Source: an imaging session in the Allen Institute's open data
# Fast motion quiets most upper-layer interneurons in the visual cortex of a resting mouse

A strong visual stimulus might be expected to recruit the inhibitory cells of visual cortex. In this mouse it mostly did the opposite. When high-contrast stripes swept past at eight cycles per second, 84% of 557 interneurons became less active. Only 6% became more active, and nearly all of those lay more than 200 µm below the surface. Many of the cells were busier in front of an empty screen than in front of the stripes.

The stripes also made the network ring. For a fifth of the viewing time, interneurons at every depth pulsed together about four or five times a second. The cortex did not copy this beat from the screen, yet the stimulus shaped how often it appeared and how fast it ran.

## The circuit and the experiment

Cortical interneurons release GABA and fall into a few families. Parvalbumin (PV) cells inhibit the cell bodies of excitatory neurons and tend to track local excitation. Somatostatin (SST) cells respond well to large stimuli and inhibit most other cell classes, including other interneurons. VIP cells mainly inhibit SST cells (Pfeffer et al., 2013; Dipoppa et al., 2018). Lamp5 and Sncg cells complete the set, with Lamp5 cells common near the surface. Because these families inhibit one another, more visual input need not mean more activity in all of them.

Here the calcium indicator jGCaMP8s was targeted to GABAergic neurons as a whole, in a five-month-old male mouse. The families can therefore be watched side by side, but none can be identified, and every family name attached to a result below is a guess. Eight planes of primary visual cortex, each 400 µm wide, were imaged 9.5 times a second at depths of 46 to 334 µm. That spans roughly layer 1 to the bottom of layer 2/3. Cells that appeared in two planes count once.

The mouse had no task. It saw 1,094 drifting gratings, presumably filling the screen, in eight directions, each for 2 s with 1 s of grey between. One series varied contrast from 5% to 80% at a drift rate of 1 Hz. The other varied drift rate from 1 to 15 Hz at 80% contrast. Both were repeated after a six-minute pause with a blank screen, and on 26 occasions a grating was left out. The logged stimulus times ran 20 s early and were shifted, and each grating's settings were inferred from its code number. The mouse never really ran, and it nudged its wheel for only 4% of the hour. Grating responses below come from the 899 trials in which it kept still. Their sizes are given as percentages of a cell's baseline fluorescence.

## 1. Suppression is deepest at 8 Hz

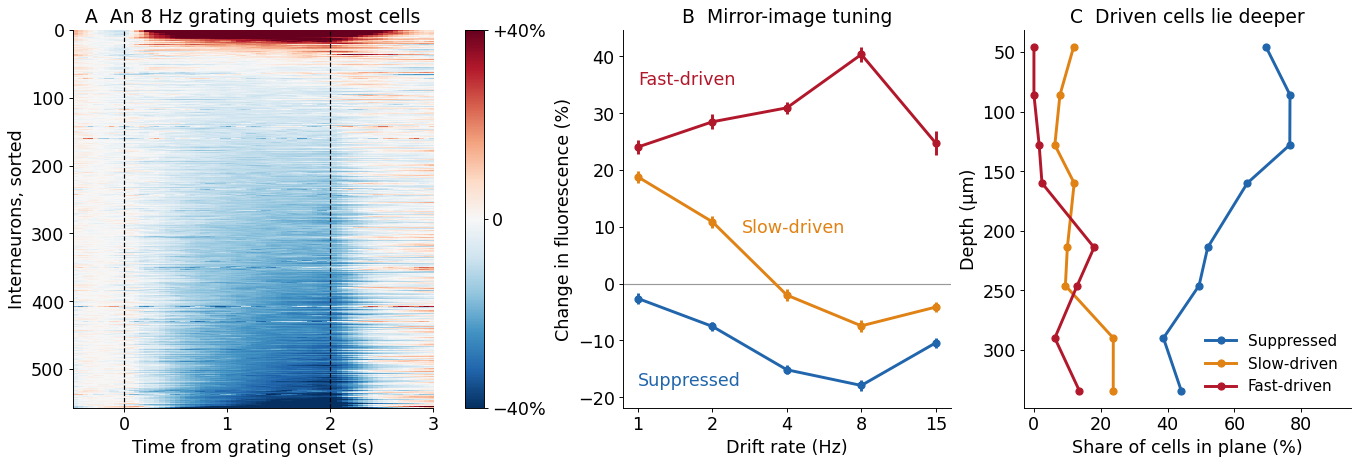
At a drift rate of 1 Hz the population was divided: 223 cells rose above their level in the preceding grey and 175 fell below it. At 4 Hz, 444 fell. At 8 Hz, or 200 degrees of visual angle per second, 467 fell and 36 rose (panel A). The average cell lost 12% of baseline fluorescence, and the population mean dropped on 96% of trials. At 15 Hz the suppression eased. Of the five rates, 8 Hz gave the lowest activity in 72% of all cells.

The fall began within 0.2 s and was half complete by 0.5 s. It half reversed within 0.3 s of the grating's end. The indicator lags behind spikes, so firing probably changed faster than this.

Compared with omitted gratings instead of the preceding grey, 73% of cells were still suppressed. Spiking inferred from the fluorescence gave about 70% by that comparison, and half against the preceding grey. Fluorescence fell in 471 cells in the first half of the session and 421 in the second, and excluding even tiny wheel twitches did not diminish the effect. The neuropil, the mesh of labelled axons and dendrites around the cells, dimmed too. But 437 cell bodies still fell after all of that surrounding signal was removed. Darkening by blood flow fits poorly with the quick recovery and with the neighbours that brightened. Eye movements and squinting could not be checked.

The breadth of the effect is unexpected. A study that identified the families by gene expression found most of them predominantly excited by gratings, with Sncg cells the exception (Bugeon et al., 2022). Its gratings were smaller, finer and briefer, and drifted at 2 Hz. Large, fast motion may push the circuit into a different regime, in which the upper layers receive either more inhibition from a few cells or less excitation overall.

## 2. A small, deep group does the opposite

The 36 cells excited at 8 Hz, here called fast-driven, were on average tuned as the mirror image of the majority (panel B above). Their mean response grew from 24% at 1 Hz to 40% at 8 Hz and dropped back to 25% at 15 Hz. At 8 Hz it kept climbing for the full two seconds, whereas at 1 Hz it peaked within the first second. Cells picked out in one half of the session showed the same 8 Hz peak in the other half. That peak came from the 19 cells that preferred 8 Hz, most of them strong responders; nine others preferred 1 Hz. Eighteen cells brightened enough to outshine the dimming neuropil with no correction at all, so the group is real even if its exact size is uncertain.

These cells had a definite place (panel C). They made up 33 of the 274 cells below 200 µm and only 3 of the 283 above. None lay in the two planes nearest the surface. They were commonest at 214 to 246 µm, where they formed 15% of the population.

The natural guess is that they are SST cells and that they silence the others. SST cells prefer high contrast (Millman et al., 2020), as most of these did, and they have the right connections. SST axons also climb towards the surface, which could explain why more than 90% of cells in the top three planes were suppressed at 8 Hz with almost no fast-driven cell body nearby.

Support for this is weak. If one group silences the other, a trial with an unusually large fast-driven response should leave the suppressed cells unusually quiet. At 15 Hz the two groups' trial-to-trial fluctuations did have a correlation of −0.47, but it vanished among trials free of the rhythm described below. At 8 Hz, where suppression was strongest, the correlation was only −0.19 and appeared in just one half of the session. At low contrast the groups rose and fell together, at +0.5 to +0.6, as if sharing an input. Deep cells close to a fast-driven cell were no more suppressed than distant ones. A loss of excitation from the unseen pyramidal cells remains an equally good explanation of the suppression.

## 3. Suppression by contrast is commonest near the surface

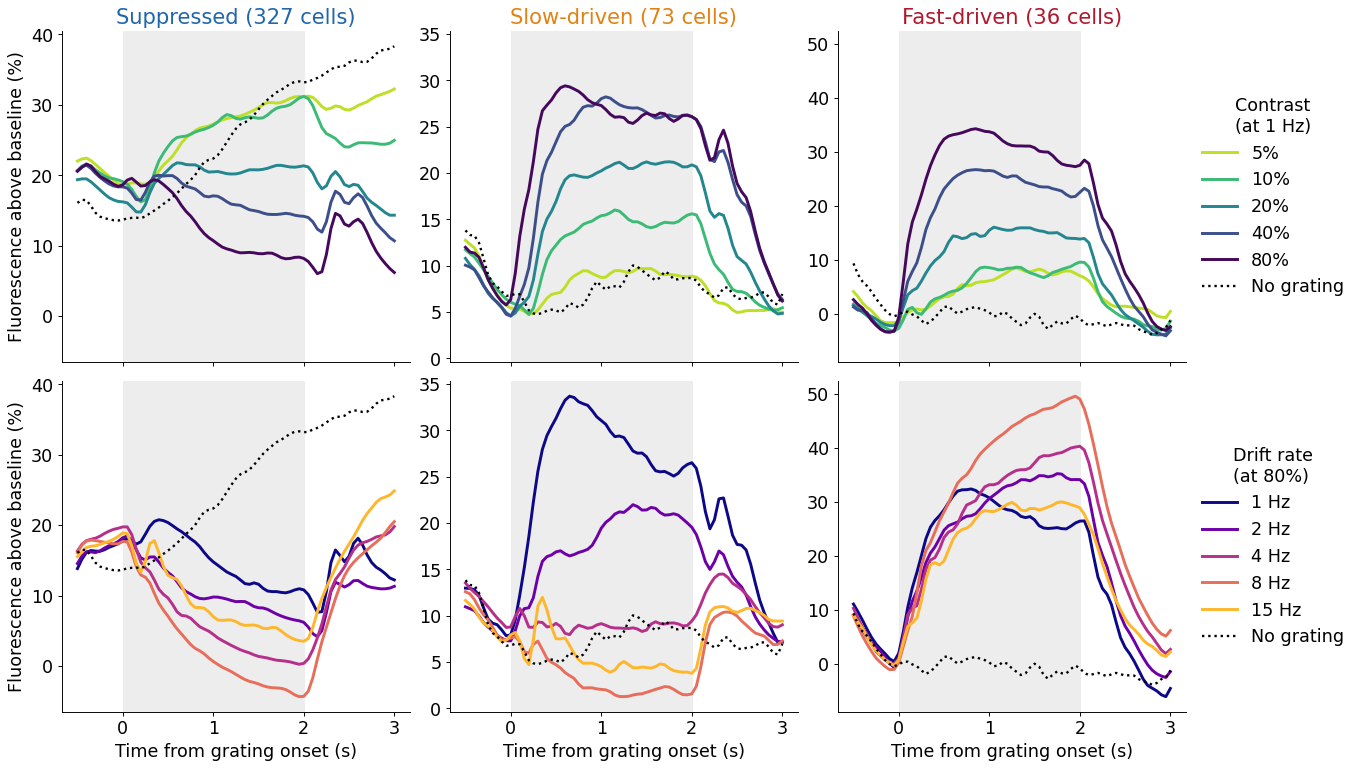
Slow gratings revealed two further kinds of behaviour. In 327 cells (59%), called the suppressed group, activity was lower at 80% contrast than at 5%. Their mean level was 28% above baseline at both 5% and 10% contrast, then fell to 21%, 16% and 11% with each doubling. Faint gratings seemed to excite them, but they rose about as far when the grating was omitted (dotted lines). Most of that apparent response was probably recovery from the previous grating.

Another 73 cells (13%), called slow-driven, increased with contrast and saturated at 40%. Their excitation depended on slow motion. The response was +19% at 1 Hz and +11% at 2 Hz, vanished at 4 Hz, and became −7% at 8 Hz. The same cell could thus be excited or suppressed by the same stripes, depending only on their speed. The remaining 121 cells had no clear overall trend with contrast. Suppressed and slow-driven cells look like the two ends of a continuum.

Suppressed cells made up 74% of the two shallowest planes and 41% of the two deepest. Slow-driven cells made up 10% of the population above 200 µm and 24% of the two deepest planes, though this second gradient appears only once the neuropil signal is removed.

VIP cells are known to be suppressed by high-contrast, full-field gratings (Millman et al., 2020), and they probably belong to the first group. But they are only about a fifth of layer 2/3 interneurons, far too few to account for it, so other families very likely join them. The slow-driven cells may include PV cells that follow nearby pyramidal neurons. If so, their collapse at 4 to 8 Hz suggests that local excitation collapses too.

## 4. Gratings set off a shared rhythm near 4 Hz

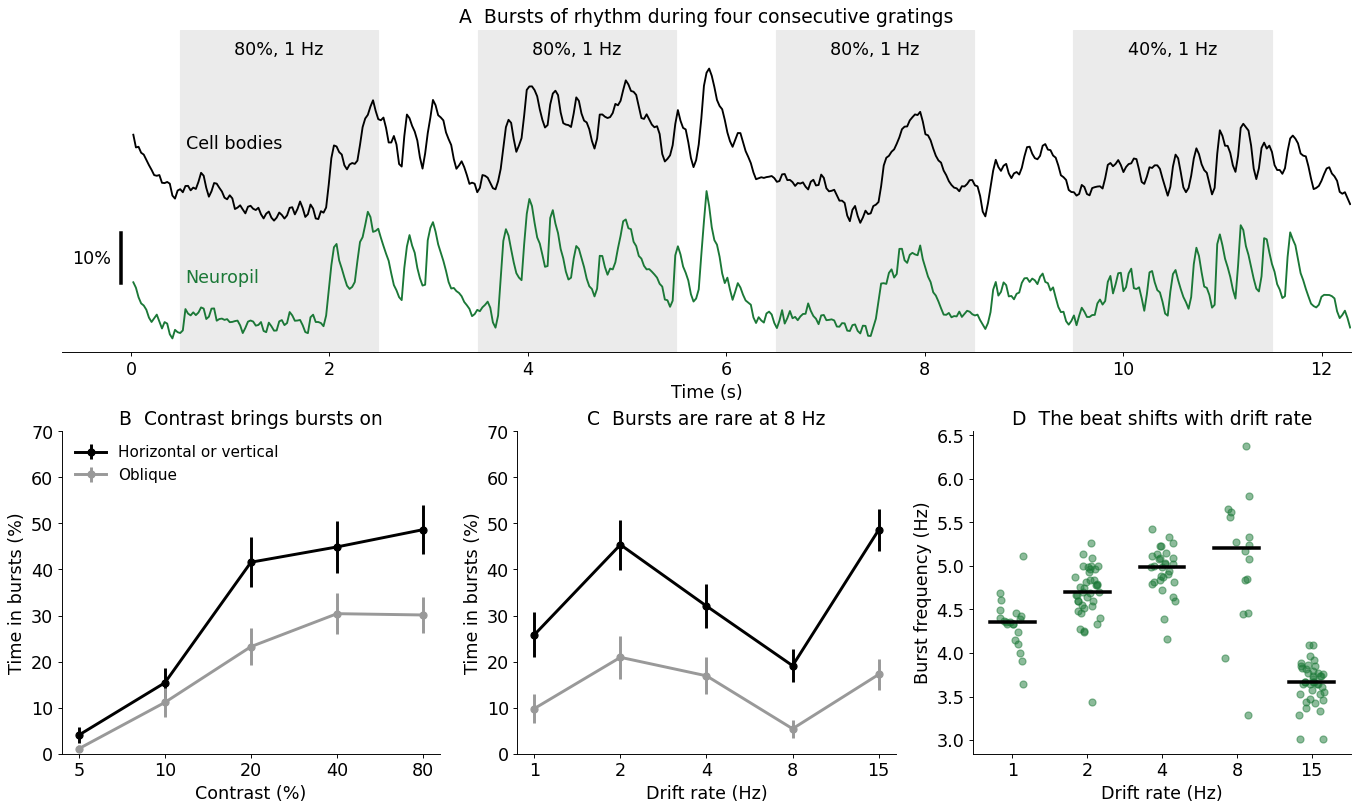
On single trials the population often broke into a train of sharp pulses (panel A). The planes were scanned at four staggered moments, so together they resolve a beat too fast for any one of them. There were 646 bursts, counted as stretches of strong 3 to 6.5 Hz oscillation in the neuropil lasting at least 0.6 s. The median burst lasted 0.9 s, or about four cycles. Bursts filled 20% of the time during the grating series and under 1% of the six-minute pause. Gratings were not essential, however: three bursts filled 12% of the 25 s before the first grating.

Almost every interneuron took part. In all, 96% pulsed in phase with the population, or 81% with the whole neuropil signal removed. A typical cell swung about 4% either side of its mean. Suppressed, slow-driven and fast-driven cells beat together despite their opposite average responses. Brain movement is an unlikely source, since it would brighten some cells and dim others, and the wheel carried no matching vibration. The rhythm does not explain the suppression either, which persisted on trials without bursts.

The end of a slow, high-contrast grating was an especially good trigger. Activity dipped 0.2 s after the stripes vanished, then peaked at 0.33 s and again at 0.57 s. At 80% contrast, bursts filled 58% of the half second around these peaks after a 1 Hz grating, but only 7% after an 8 or 15 Hz grating.

This closely resembles the 3 to 5 Hz rhythm known from electrical recordings in awake mice. That rhythm is evoked by visual stimuli, makes cortical neurons less responsive (Einstein et al., 2017), and is tied to the loop between thalamus and cortex (Nestvogel and McCormick, 2022). Rhythmic input from that loop would explain why interneurons with opposite visual responses share one phase. Similar oscillations emerge as stimuli become familiar over days (Gao et al., 2021). This mouse's earlier exposure is unknown, but bursts did not grow within the hour, filling 21%, 21%, 19% and 18% of the four successive series.

## 5. The stimulus shapes how often the network rings, and how fast

Bursts grew commoner with contrast. They occupied 3% of the time from 0.5 s to the end of a grating at 5% contrast, 31% at 20% contrast and 40% at 80% contrast (panel B above). Among drift rates they were rarest at 8 Hz, at 12%, and commonest at 2 and 15 Hz, at 33% (panel C).

Two other influences were surprising. At contrasts of 20% or more, gratings inferred to be horizontal or vertical produced twice as much bursting as oblique ones, 38% against 19%, and the difference held in both halves of the session. The visual pathway may respond more to such edges. Context also mattered. The identical 1 Hz, 80% grating gave 40% bursting when mixed with fainter gratings and 18% when mixed with faster ones. Any adaptation behind this is probably slow or specific to fast motion, since the preceding grating's contrast made no detectable difference.

The beat shifted without following the stripes (panel D). Its median frequency was 4.4, 4.7, 5.0 and 5.2 Hz for drift rates of 1, 2, 4 and 8 Hz, though the last value rests on only 16 scattered trials. At 15 Hz it dropped abruptly to 3.7 Hz. A 4 Hz grating, which could most easily have captured the rhythm, left it running at 5 Hz. Midway through a grating, its phase differed almost at random between trials. This fits an internal oscillator whose pace depends on steady input. Faster stripes might shorten the silent part of each cycle, but the slow, frequent bursts at 15 Hz are unexplained.

The fast-driven cells stood apart here too. For a given stimulus, trials with more bursting had less average activity in these cells (correlation −0.46), while the other groups were slightly more active. Their first half second of response did not predict later bursting, however. They may mark a non-oscillating state without causing it.

## 6. An empty screen and small movements both lift the majority

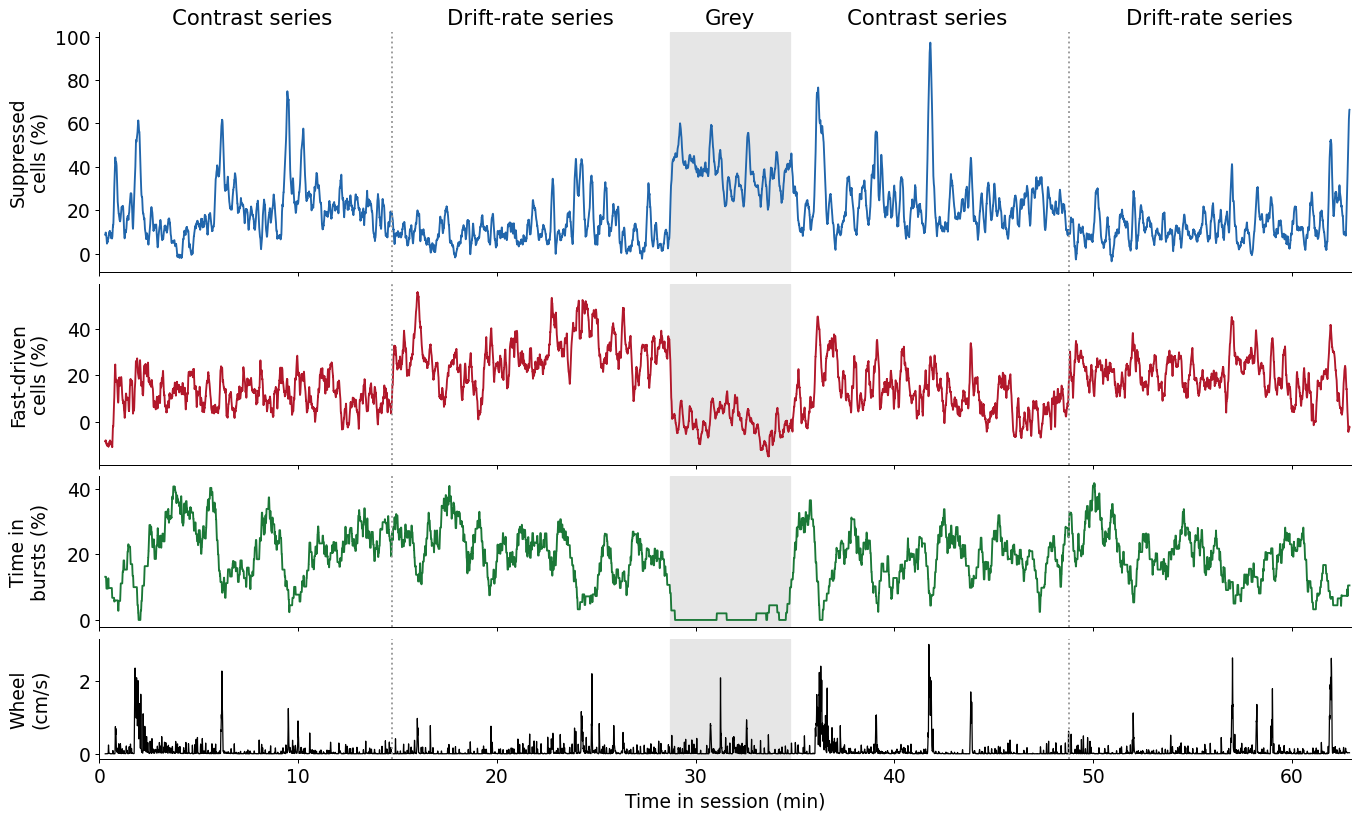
When a grating was omitted, the suppressed cells climbed from 14% above baseline to 38% over three seconds. One second of grey was therefore too short for them to recover, and a steady train of gratings kept them down. During the six-minute pause they averaged 37%, against 11% in the five minutes before and 23% in the five minutes after. Overall, 69% of interneurons were more active in the pause than during the grating series. The rise recurred within seconds of the session's last grating. The fast-driven cells did the reverse and sank to baseline.

During the pause the suppressed cells sagged, from 45% in the first minute to 36% in the last. Part of their high activity may be a rebound from prolonged stimulation, or arousal caused by the change. No pupil measurement was available to separate these. Their level before the first grating is uncertain, 8% to 32% depending on the baseline chosen.

Small wheel movements, at a few centimetres per second or less, came with higher activity in 85% of cells and lower activity in only eight cells. All three groups rose, the suppressed cells most, by 31% of baseline. The rhythm all but disappeared, filling under 1% of moving time against 21% of still time during the grating series. Arousal signals such as acetylcholine are a likely cause of both effects. Movement did not override the stimulus, since high contrast still lowered the suppressed cells on trials in which the wheel moved.

## 7. Cells keep their preferences and their partners

Cells rarely swapped roles over the hour, although the focus drifted by about 10 µm. Of 328 cells that could be assigned to a group in each half separately, 321 kept the same group. About a quarter of all cells, however, qualified for a group in only one half. Nearly all driven cells, 107 of 109, were tuned to the grating's direction or orientation. The tuning was broad, with the orthogonal response typically about half of the best. Among 361 cells of any group tuned in the first half, preferred orientation moved by a median of 12° in the second. That is little more than the 9° between alternate trials. In 72% of them it stayed within 22.5°, against 29% expected by chance.

Cells that fluctuated together across repeats of a grating also tended to fluctuate together during the pause. The two patterns of pairwise correlation matched with a coefficient of 0.53, and removing the fluctuation common to all cells did not weaken the match. The fast-driven cells remained a team with nothing to look at: their mutual correlation was 0.20, against 0.10 with suppressed cells.

Depth mattered more than sideways distance. During the pause, cells in one plane had a mean correlation of 0.20 when less than 100 µm apart and 0.15 when more than 300 µm apart. Cells nearly above one another, but more than 130 µm apart in depth, reached only 0.09. Shared neuropil signal may inflate the values within a plane, but the order survived its full removal. The effect came mainly from the upper four planes, whose cells correlated at 0.21. Cells in the two deepest planes correlated at 0.10, both with each other and with cells far above. The superficial interneurons thus fluctuate as one broad sheet, perhaps because they share inputs arriving near the surface.

## What this session leaves open

These results come from one patch of cortex in one mostly motionless mouse, and calcium in interneurons is not a direct measure of the inhibition they deliver. Within those limits, strong fast motion quieted most interneurons at every depth and drove a few deeper ones. Identifying those cells would test the SST guess. Silencing them during an 8 Hz grating would show whether they quiet the majority and hold off the rhythm, or merely keep firing while the rest of the circuit loses its drive.

